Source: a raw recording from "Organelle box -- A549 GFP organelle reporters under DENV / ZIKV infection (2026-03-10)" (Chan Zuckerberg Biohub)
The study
Live A549 human lung adenocarcinoma cells, each well carrying one GFP-tagged organelle marker (NPM1, H2BC21, ACTB, SLC3A2 or G3BP1), were imaged in 3D every 6 h on a spinning-disk confocal, in two uninfected wells and in wells infected with dengue or Zika virus. The collection allows organelle markers and cell appearance to be compared across these conditions.

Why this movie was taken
It is one field of uninfected control well B5, one of 29 uninfected G3BP1 fields (wells A5 and B5), for comparison with 16 dengue and 16 Zika fields. It was not chosen for what it shows. Left: GFP-tagged G3BP1, a marker for stress granules, as a maximum projection that may not span the whole cell depth (gamma 0.7, fixed contrast; the brightest parts can saturate). Right: label-free phase of the same field, one plane, reconstructed from brightfield. Scale 0.353 µm per pixel. There are only 4 frames, at 0, 6, 12 and 18 h after the first; cells can move, divide or detach unseen between them. Bleaching, drift and focus are not corrected. Fields of one well may overlap and are not independent replicates.

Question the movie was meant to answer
Without virus, how are the G3BP1 signal and the cells' number, shape and arrangement at each time point, and does anything change over 18 h?

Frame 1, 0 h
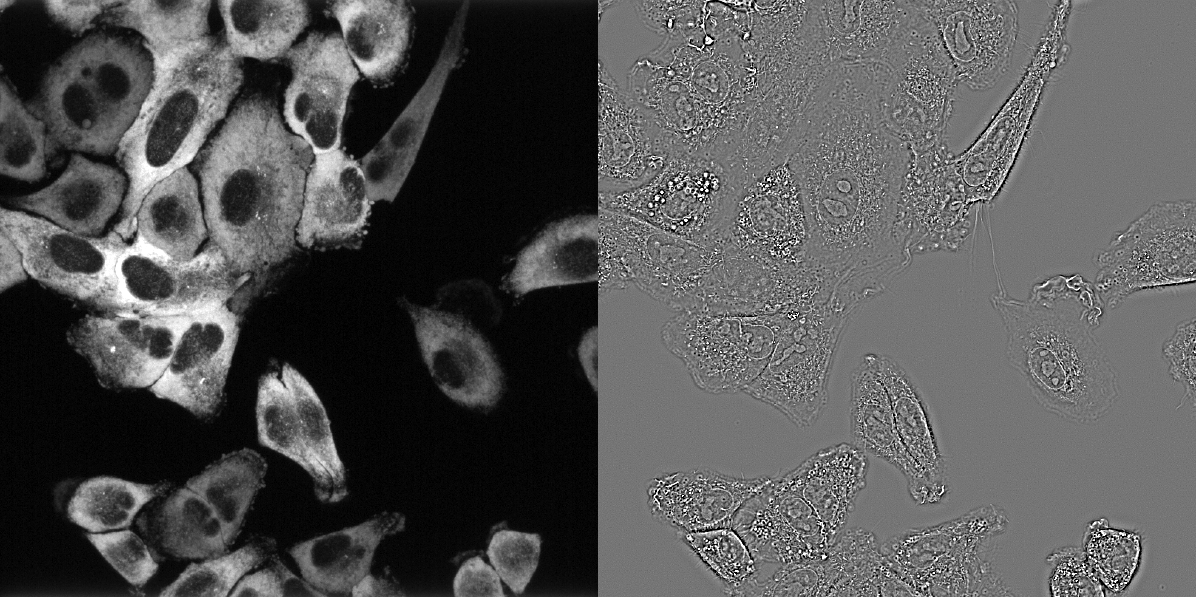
These A549 lung carcinoma cells are unstressed for the most part: G3BP1 fills the cytoplasm diffusely and is largely kept out of the nuclei, which stand out as dark ovals. G3BP1 is an RNA-binding protein. When stress stalls translation, typically through eIF2α phosphorylation, unpacked mRNA accumulates and G3BP1 condenses with it into stress granules. In other work, flaviviruses such as Zika interfere with that response (PMC6613768), so this uninfected well shows what G3BP1 and the cells do without virus.

Departures from the diffuse pattern are small. Two neighbours at the lower edge of the main island each hold one or two compact bright spots; a large spread cell and several cells along the island's top and outer edge have faint clusters beside the nucleus. Such sparse, perinuclear foci could be small granules or G3BP1 or autofluorescent material at vesicles; they do not resemble the many scattered granules of an acute stress response. Brightness differs widely between neighbours, probably from expression level and cell thickness.

The culture is subconfluent, with one cohesive island, smaller groups and open substrate. Several nuclei look lobed or multiple, plausible in this aneuploid cancer line, though cytoplasm above or below a nucleus can mimic lobes in a projection. Phase shows thin strands, probably retraction fibres, joining an elongated cell with two nuclei to an isolated one, and two slender cells lie side by side, possibly sisters.

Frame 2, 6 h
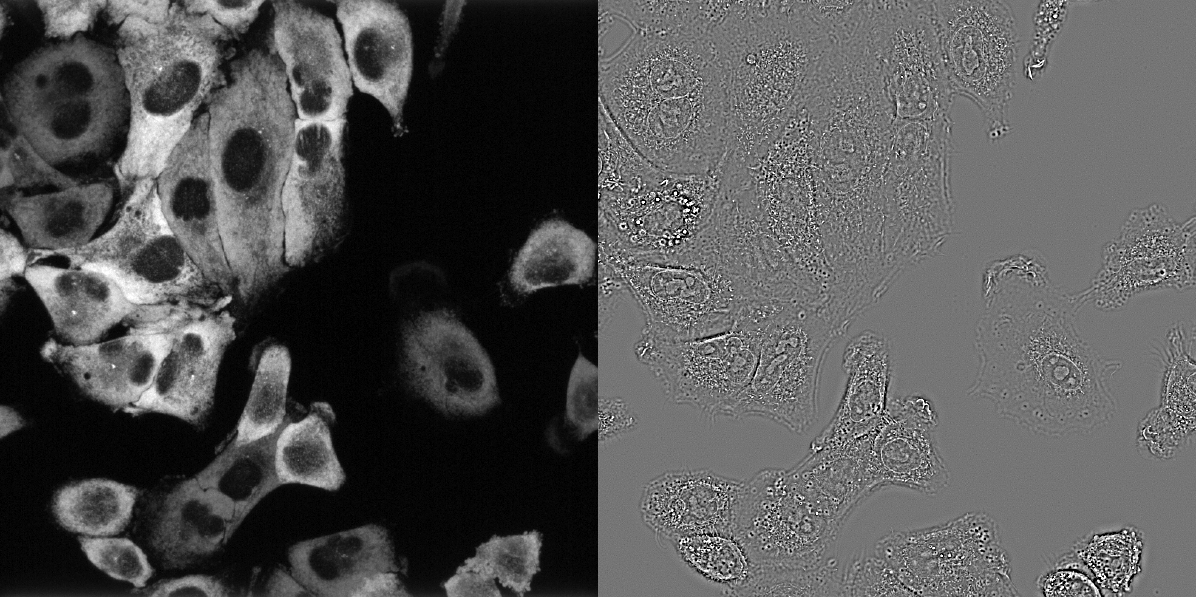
The uninfected cells are still moving and rearranging, with no sign of a stress response: G3BP1 stays diffuse in the cytoplasm and low in nuclei. The two lower-edge neighbours still hold compact foci, and a cell just above them now shows one too, though its identity across the gap is uncertain. Foci still present after 6 h, without wider granule assembly, slightly favour a long-lived structure over an acute stress granule, but the marker cannot settle this.

In the island, the large spread cell and its rounder neighbour have narrowed and now lie flush, while the edge cell beside them has lengthened along the margin. Actomyosin pulling and adhesion turnover probably drive this. G3BP1-bright streaks cross its indented nucleus, probably cytoplasm in nuclear folds.

The spindle cell has largely left the field and its strands are gone, consistent with retraction fibres. The slender pair has apparently splayed apart and joined the lower group. No mitotic cell is visible, but divisions could have been missed.

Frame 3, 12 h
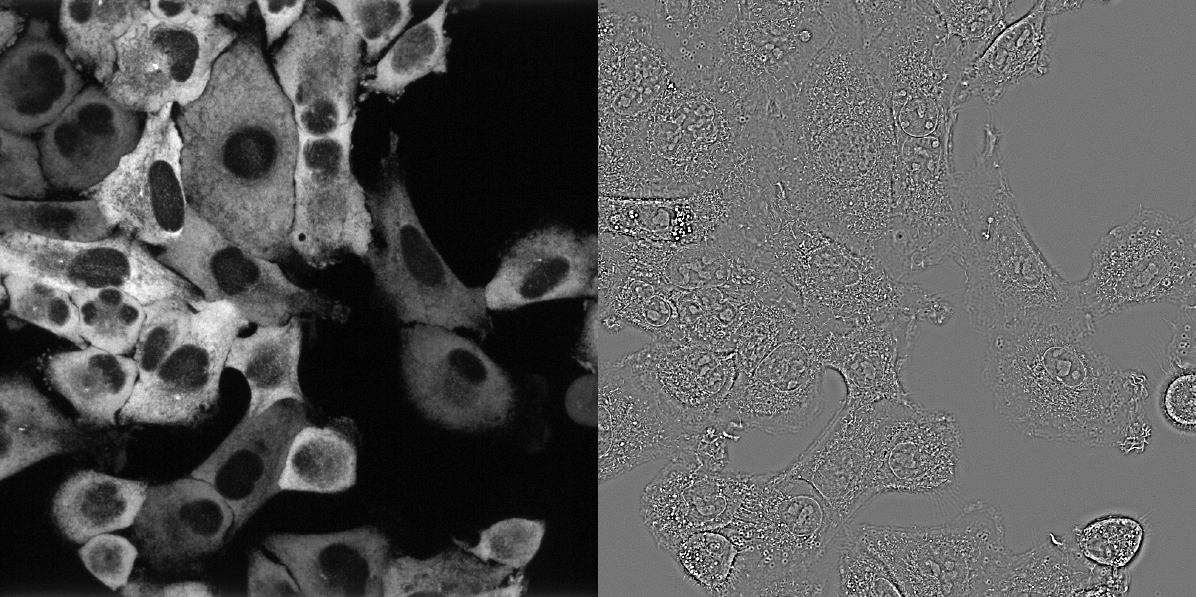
The uninfected cells are closing gaps while G3BP1 stays mostly diffuse, so active migration goes on without a stress response. The narrow island cell has slid past its large neighbour and pushes a ruffled front into open substrate. The large cell has spread wide again, and its nucleus is now rounder, somewhat larger and evenly granular in phase, with no nucleoli of the kind it showed at 0 h. Nucleoli disassemble as chromatin condenses, so this cell may be in late G2 or prophase, although one phase plane can miss nucleoli in a flat cell.

The upright cell of the lower group now appears to bridge to the island. A dim elongated cell with a trailing tail touches two previously isolated cells; its single nucleus makes it an imperfect match for the two-nucleus spindle cell, so its origin is open. The lower-edge neighbours still hold foci, one compact and one faint, and a few brighter cells have perinuclear spots, still without widespread granules.

Two small cells, one with a three-lobed or multiple nucleus, sit together near where a cell with an apparently bilobed nucleus lay at 6 h. That earlier cell is probably the one now just above them, since phase showed it with a single oval nucleus and similar winding nucleoli; the pair could be arrivals or daughters of a neighbour. A cell cut by the field's edge is round and phase-bright, with even G3BP1 and no evident nucleus, consistent with mitosis, but detachment is possible.

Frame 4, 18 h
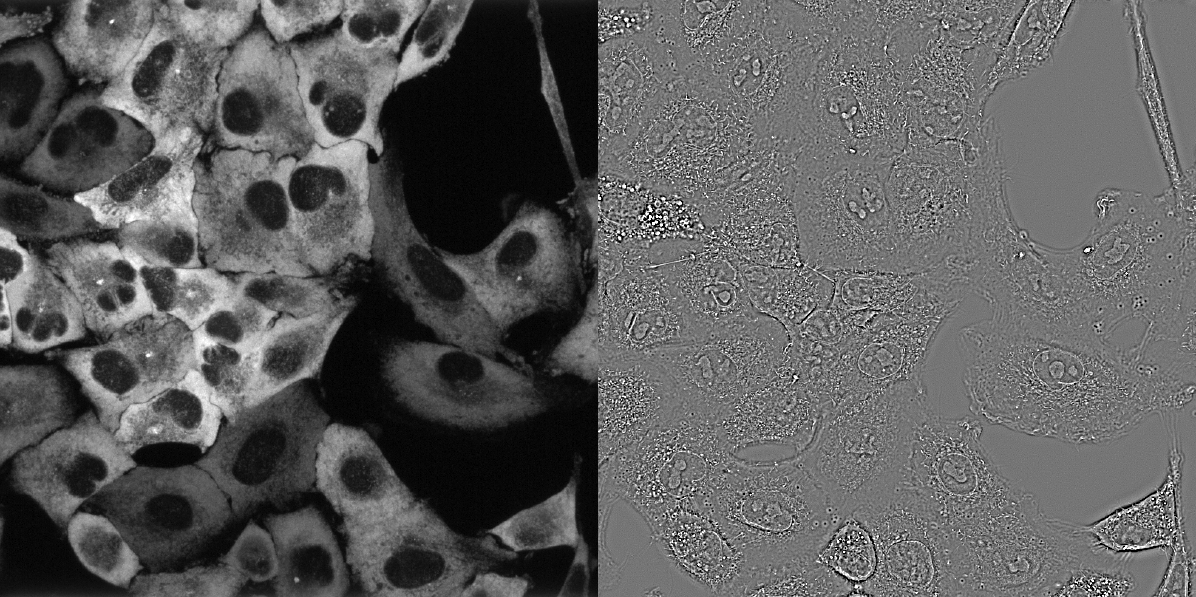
The uninfected culture is knitting into a more continuous sheet while G3BP1 stays largely diffuse, so spreading and crowding proceed without widespread granule assembly. The gap between the main island and lower group has shrunk to a small lens-shaped hole, and the dim elongated cell lies along the island's edge, its free border drawn into a smooth concave arc, probably under actomyosin tension. A very slender cell now reaches in from the field's edge across remaining open substrate.

The large spread cell has probably divided. Two cells of similar dim G3BP1 occupy its place, each with a smaller oval nucleus holding several bright nucleoli, as expected after nuclear reassembly. Its two brighter edge neighbours still lie alongside, one recognisable by a small satellite lobe, so four nuclei stand where there were three. The nucleus without visible nucleoli at 12 h supports division over arrival, though the act itself fell in the gap. The round cell is no longer evident and spread cells occupy that edge; mitotic exit, detachment or departure all fit.

Several crowded cells have compact juxtanuclear foci, some beside nuclear indentations, but bright foci are no denser per cell-covered area than at 0 h. That position, usually one cluster per cell, favours a centrosome-, Golgi- or lysosome-associated structure over acute stress granules, but proves neither. At least two small crowded cells now have nuclei in about three parts, so the one seen at 12 h cannot be matched with certainty; persistence and newly formed lobes both remain possible.

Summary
G3BP1 is a cytoplasmic RNA-binding protein that condenses with untranslated mRNA when stress stalls translation. In these uninfected A549 cells it stayed mostly diffuse and low in nuclei at 0, 6, 12 and 18 h, so no widespread stress-granule response was captured. Meanwhile the cells kept migrating and remodelling their contacts. At 0 h they formed an island, smaller groups and open substrate. By 6 h a large spread cell had narrowed against its neighbours, and the slender pair had apparently joined the lower group. By 12 h the large cell had spread again, a neighbour had pushed a ruffled front outward, and cells bridged the groups. By 18 h the island and lower group were nearly continuous around a small hole, though open substrate remained. Adhesion turnover and actomyosin contraction probably drove this. Cells became more numerous, through division, entry or both. The large cell probably divided between 12 and 18 h: its nucleus showed no nucleoli at 12 h, and two similar, smaller cells held its place at 18 h. A round cell at 12 h also suggests mitosis, but no division was seen directly.

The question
The movie answers partly. All four frames show mostly diffuse cytoplasmic G3BP1, with wide differences between cells and a few compact foci, whose density per cell-covered area did not rise over 18 h. Visible cells rose from about 34 at 0 h to 37, 42 and 45, and the area with G3BP1 signal grew from roughly half to about three-quarters of the field, nearly all of it after 6 h; edge and overlapping cells make the counts approximate. Shapes ranged from broad to spindle-like, and arrangement shifted from separate groups toward a sheet. Six-hour gaps hide divisions, arrivals and short-lived granules, and uncorrected bleaching and focus weaken intensity comparisons, although median cell brightness fell only about a tenth. One control field cannot establish how infection differs. Still, two other uninfected fields, one from each well, were also flat, whereas in one dengue and one Zika field of the same experiment bright foci became about five to seven times denser by 18 h.

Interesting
1. Compact foci, often one cluster beside the nucleus, recur in the lower-edge neighbours from 0 to 12 h (one only faintly at 12 h) and in several crowded cells at 18 h. They could be small granules, G3BP1 at lysosomes, where it resides in unstressed cells (PMC8586448), or at the centrosome, or autofluorescence. Their presence is fairly certain, their identity is not. Test: untagged cells, LAMP1, pericentrin and poly(A) RNA co-staining, and cycloheximide, which should dissolve stress granules.

2. Lobed or multiple nuclei recur, with one three-lobed nucleus at 12 h and at least two in small crowded cells at 18 h. This could reflect faulty mitosis, a weak nuclear envelope or crowding; moderately sure, because overlying cytoplasm can mimic lobes in the projection and some such nuclei look single and oval in phase. Test: lamin and DNA staining in 3D, with imaging every few minutes.

3. One island cell is packed with large phase-bright vesicles in all frames, probably the same cell, while its G3BP1 stays diffuse. These could be lipid droplets, vacuoles or lamellar bodies, since A549 resembles alveolar type II cells; identity is uncertain. Test: BODIPY, LysoTracker and ABCA3 staining.

